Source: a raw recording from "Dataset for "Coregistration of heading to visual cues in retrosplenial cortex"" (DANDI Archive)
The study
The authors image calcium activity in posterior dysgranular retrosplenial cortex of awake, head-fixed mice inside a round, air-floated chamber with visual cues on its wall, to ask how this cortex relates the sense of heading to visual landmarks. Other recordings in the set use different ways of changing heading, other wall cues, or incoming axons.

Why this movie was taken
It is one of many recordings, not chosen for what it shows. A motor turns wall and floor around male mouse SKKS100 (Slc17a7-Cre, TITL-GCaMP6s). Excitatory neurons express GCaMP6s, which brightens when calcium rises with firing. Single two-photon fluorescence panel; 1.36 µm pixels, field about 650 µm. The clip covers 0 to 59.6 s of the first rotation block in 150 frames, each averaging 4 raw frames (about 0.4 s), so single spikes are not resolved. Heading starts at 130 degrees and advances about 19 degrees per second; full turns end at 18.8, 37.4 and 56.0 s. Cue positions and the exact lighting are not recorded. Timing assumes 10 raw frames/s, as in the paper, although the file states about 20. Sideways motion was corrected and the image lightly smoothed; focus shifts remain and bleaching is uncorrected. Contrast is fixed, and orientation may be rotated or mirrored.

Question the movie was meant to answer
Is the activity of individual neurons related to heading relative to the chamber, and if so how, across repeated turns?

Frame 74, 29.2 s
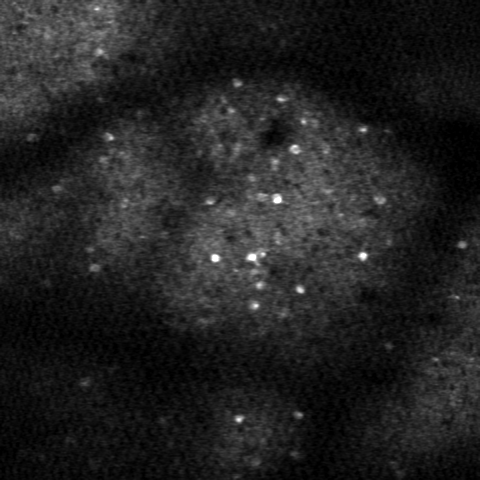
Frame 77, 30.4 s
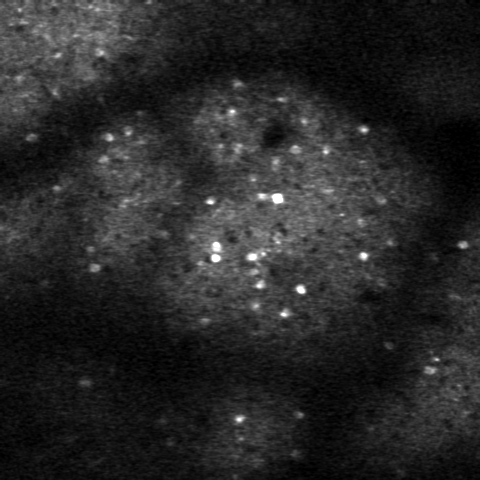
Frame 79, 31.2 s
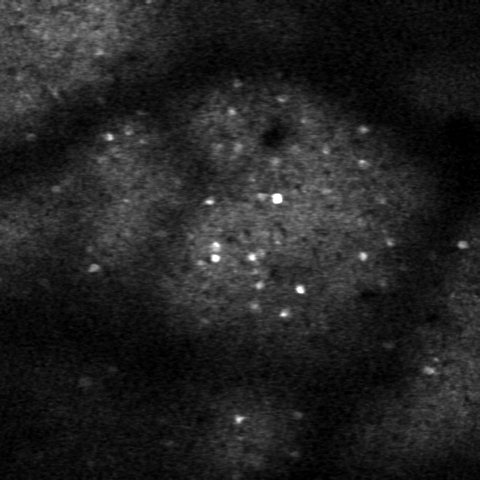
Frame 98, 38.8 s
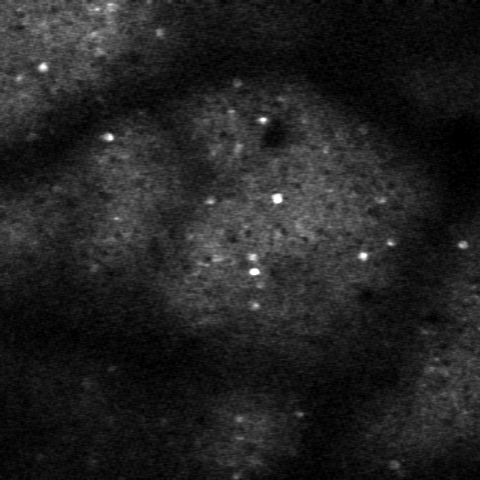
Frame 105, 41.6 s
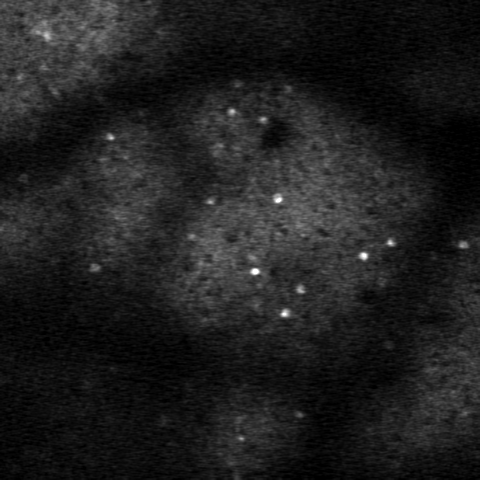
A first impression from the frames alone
Two upper-corner neurons hand over to each other with nearly the turn period, but only from the second turn onward. Seen: the neuron nearer the field edge is bright about 22.0 to 27.2 s and again about 40.8 to 49.2 s (heading near 200 to 300 and 200 to 0 degrees). Its neighbour toward the vessel is bright about 34 to 38.8 s and 52 to 57.6 s (near 60 to 165 degrees both times). Onsets of each cell repeat after about 18 to 19 s, close to the 18.6 s turn. Neither shows this clearly on the first turn. The notes treated them separately and downgraded one for missing a pass. Inference: together they look like complementary heading preferences that appear only after one turn of experience, as if the heading signal had to be anchored to the chamber. Each has only two cycles and the pair was picked from many cells. A depth movement repeating with platform torque could also alternate two cells lying at different depths.

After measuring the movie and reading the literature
Two neurons alternate, but no first-turn anchoring shown
Two nearby brain cells really do take turns lighting up after the first turn of the mouse's chamber, but one was already fading from earlier activity when the clip began and the other stays dark when its starting direction comes round again, so two bursts each do not show a compass signal that needs one turn to lock on.

Two retrosplenial neurons 42 µm apart brighten in turn after the first rotation; this part of the first reader's account is right. Cell A, nearer the field edge, is bright at about 21-28 and 39-50 s; cell B at about 34-41 s and from 51.6 s. The somata brighten while the surrounding rings barely change. A's bouts begin near headings 168-192, B's near 50-83, and deconvolved activity agrees (A 237 and 262, B 101 and 107).

What argues for tuning should be said first. A's turn 2-3 match beats all but one of 36 shifts, and B recurs best at 18.4 s. Nearby complementary pairs of late cells, pooled over six movies, number 2 against 0.13 expected, though that test was designed after seeing this pair and treats cells as independent.

The claim that preferences appear after one turn and then hold fits the cells poorly. B is raised and decaying in the first frame, at heading 130, then silent on the next pass. A, at headings 166-204, is dark on turn 1, bright on turns 2 and 3, and dark again on turn 4, although the clip ends before that pass is complete. A is thus on for 2 of 4 sampled passes; B is off on 1 of 4.

Counts do not single out the first turn. In this movie 4 of 19 first-turn-quiet cells repeat on turns 2-3, against 2.2 expected. Over six movies it is 20 of 115 against about 13 (P = 0.026, or 0.119 when cells shift together), but without rec_16005647 it is 12 against 11.1. Cells quiet on the middle turn show a similar excess, 8 of 39 against 4.1. Late-only injected signals are recovered in 31 of 40 cells, so the method is not blind.

In rec_16005708, the same field, B is silent for 43 s and then fires twice, 10 s apart, at different headings; A's spot shows no comparable bout. Cues or depth may differ.

Averaging four frames or cutting the clip cannot create brightenings lasting 7-10 s, but cutting hides what came before and limits each cell to two bouts. Stripes overlap B's second bout only in part. Masked tissue texture does not predict either cell; a small focus shift stays untested.

The nearest opened paper, PMC13092332, already describes retrosplenial position fields with onset laps and missed laps; nothing new is established here for heading. I favour slow, unreliable bursting (68%) over intermittent heading tuning (25%); first-turn anchoring is about 3%. Bouts and missed passes are seen; the cause is untested. Later blocks with behaviour video would decide.

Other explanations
1. Weak or intermittent heading tuning, not tied to the first turn, about 25%; strongest for B. For: matched headings on turns 2 and 3, B already fading at heading 130 at t = 0. Against: B's missed turn-1 pass, A's missed turn-4 onset, B at other headings in rec_16005708.
2. Heading preference anchored only after one turn, about 3%. For: late repeats slightly exceed chance when pooled (20 of 115), while the mirror pattern, quiet on turn 3, does not (9 of 88 against 10.8). Against: that excess comes from rec_16005647; cells quiet on the middle turn show a similar excess (8 of 39 against 4.1), which anchoring does not predict; B active before the clip; A lost on turn 4; turn 2-3 similarity is not above turn 1-2 (0.031 and 0.045).
3. Focus movement, about 2%. Rings are flat and, with the cells masked, structural components explain A and B no better than shifted traces (near: R2 0.32, 0.16; shifted 95% 0.39, 0.33). No structural peak at the turn lag. Against my reading: slow structural drift exists in this corner (first to last block correlation 0.78), and an unmasked regression without a null gave 0.79 and 0.90. A z-stack is missing.
4. Neuropil, striping, averaging or excerpting, about 1% for the brightenings. Stripes (about 1-3, 12-14, 27-29, 51-58 s) cover much of B's second bout but not its first or most of A's bouts.
5. Mutual inhibition, about 1%; nothing beyond timing.

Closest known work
Nearest: PMC13092332 (opened, passages): retrosplenial position fields in virtual reality have an onset lap, are not expressed on every lap, and develop over several laps in a novel context; familiar early laps already match late laps. Differs: position, not heading; many laps. What would be left as new is the same for heading during passive rotation, which this clip does not establish.
PMC10082791 (opened, passages; source): same preparation and question; reliable trial-averaged cells.
PMC7064342 (opened, passages): retrosplenial spatial code improves with training and weakens when the display is decoupled from the mouse; sessions, not one turn.
PMC10932540 (opened, passages): 12% of mouse RSC cells heading-selective; pair offsets weakly conserved after cue rotation (r = 0.28); heading frame drifts. Tetrodes, no head fixation.
PMC7438634 (opened, passages): stable and unstable visual responses in RSC over weeks; different stimulus and timescale.

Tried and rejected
Depth: structural components first seemed to explain 79% and 90% of A and B; with the cells masked and a shifted null, not above chance.
Population anchoring: zero-shift turn-to-turn similarity ranks 13 and 17 of 36 in this movie.
Side lead: in rec_16005647, 8 of 16 first-turn-quiet cells repeat against 2.0 expected. The zero shift ties for first under a common shift, several peak headings disagree (98 and 358), and cells are mutually correlated (median 0.29). Not claimed, but it drives the pooled excess.
'Not real' refers to the claimed first-turn anchoring; the fluorescence bouts are real.
Could not be run: later rotation blocks, unsmoothed raw data, z-stack, behaviour video.

